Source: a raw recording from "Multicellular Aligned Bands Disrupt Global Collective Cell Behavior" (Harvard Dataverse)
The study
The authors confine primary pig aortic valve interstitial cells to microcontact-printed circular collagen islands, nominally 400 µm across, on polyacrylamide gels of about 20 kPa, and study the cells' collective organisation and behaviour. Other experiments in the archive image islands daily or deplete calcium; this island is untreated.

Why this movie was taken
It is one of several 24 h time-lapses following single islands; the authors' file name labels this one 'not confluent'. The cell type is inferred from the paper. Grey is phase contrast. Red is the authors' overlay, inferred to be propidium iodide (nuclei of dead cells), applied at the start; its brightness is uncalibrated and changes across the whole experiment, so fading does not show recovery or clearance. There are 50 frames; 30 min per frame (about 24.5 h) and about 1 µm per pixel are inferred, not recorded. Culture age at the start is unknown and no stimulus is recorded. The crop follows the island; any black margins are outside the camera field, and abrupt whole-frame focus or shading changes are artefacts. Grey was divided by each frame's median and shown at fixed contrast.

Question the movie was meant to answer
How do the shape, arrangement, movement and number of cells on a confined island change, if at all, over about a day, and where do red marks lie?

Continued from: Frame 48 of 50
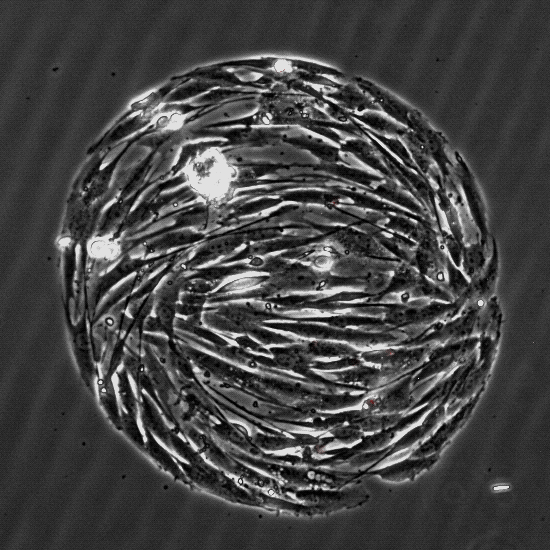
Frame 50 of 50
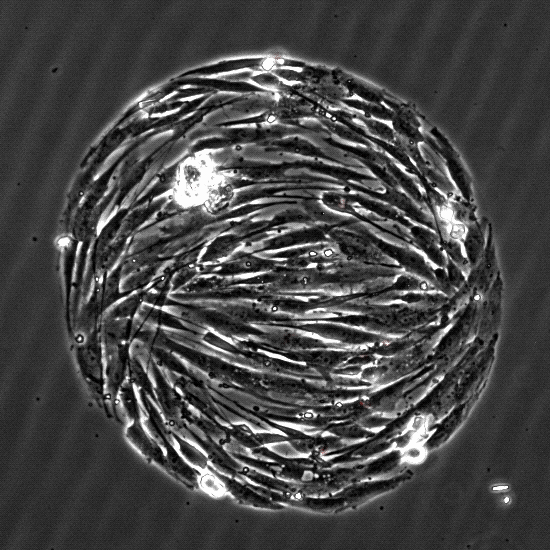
The island ends the day still dividing, with its alignment strongly organised. The pairs above and below the clump lost their brightness within one frame interval, leaving elongated cells. Near the lower flank, a cell rounded and became two bodies about 30 µm apart, oriented obliquely to their neighbours, so division does not always follow the local axis. New bright pairs at the opposite flank and lower rim are probably also dividing. Two more interior cells were bright and rounded for a single frame, then dimmed without a visible pair.

The arched cells near the flank have given way to a convergence about 30 µm nearer the edge, so interior cells fan between two opposing foci that now lie roughly 320 µm apart. This matches the paired orientation defects of other confined spindle-cell layers (PMC8767198), and shows that the foci still move. Rim cells extended along the boundary and largely refilled the lower notch, but interior gaps remain, so confluence is unproven.

The clump briefly bore two rounded bodies, then a granular lobe. At the upper rim, a bright cell stays compact beside faint propidium iodide, favouring death or detachment over division.

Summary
Valve interstitial cells on this disc follow its boundary, pull on one another and divide. Times assume 30 min per frame. At the start, broad cells left pale gaps, and a strand joined two clumps. By 3.5 h the strand had slackened and the lower clump had recoiled; by 8 h the clumps had merged. That suggests released tension, though no force was measured. The clump later opened and closed between about 14 and 20.5 h but stayed on the island.

Spread cells repeatedly rounded, became paired bodies and flattened, usually along the local axis. These probable divisions ran throughout, most densely around 5–8 h and 20–22.5 h. Gaps and rim notches opened and closed as cells redistributed. By 24.5 h more slender, closely packed spindles ran between two opposing foci inside a circumferential rim, with some gaps left.

The island spans roughly 440–465 pixels, so the nominal 400 µm gives about 0.9 µm per pixel; distances at 1 µm per pixel are about a tenth too large.

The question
Partly answered. The disc outline and circumferential rim persisted, while interior cells became slenderer and more closely packed (frames 1, 29, 50). Focus changes exaggerate some of this. The whole island did not turn as one body, but its rim cells slid steadily in one direction, anticlockwise as displayed, at about 6 µm/h (some 45° in the day), while the central cells barely turned. Cells also moved locally, closing and opening gaps (frames 15–19, 38–44). Cell number probably rose, given many paired bodies (frames 8–19, 42–50), but nuclei were not counted and losses are uncertain.

Propidium iodide marked about seven sites: one in the clump, one in the upper interior, the others lower (frames 1, 17). They moved with neighbouring cells. Signal was undetectable in frames 21–25, then returned faintly, with sharper focus, at most of the old sites, so later death is hard to judge. A new rim mark at frame 42 is the best candidate.

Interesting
1. Two orientation foci were present from the first frame and persisted, about 210–260 µm apart for most of the day and about 320 µm at the end. One began near the lower clump. Three other islands also show opposing foci, without this paired clump, and spindle cells on discs elsewhere form two such defects (PMC8767198). So the boundary probably sets the pattern; whether the clump chose its axis is open. Map orientation in many islands, and remove clumps by laser.

2. The rim slides past the interior. Two other islands slid the same way and one the opposite way, so the direction is not fixed. Perhaps polarised rim cells follow one another along the boundary. Track nuclei, and inhibit myosin.

3. The clump merged and reopened without steadily spreading. It may be a contractile aggregate; pig valve cells form dense 50–200 µm nodules even in basal medium (PMC3482191), but its composition is unknown, so this is a guess. Traction microscopy with blebbistatin, plus staining for smooth-muscle actin, matrix and mineral, would test it.

4. Divisions seemed to cluster at about 5–8 h and 20–22.5 h. Several cells also rounded at 9.5–11.5 h, so true synchrony is doubtful. Count mitoses in every frame with a nuclear or FUCCI reporter.

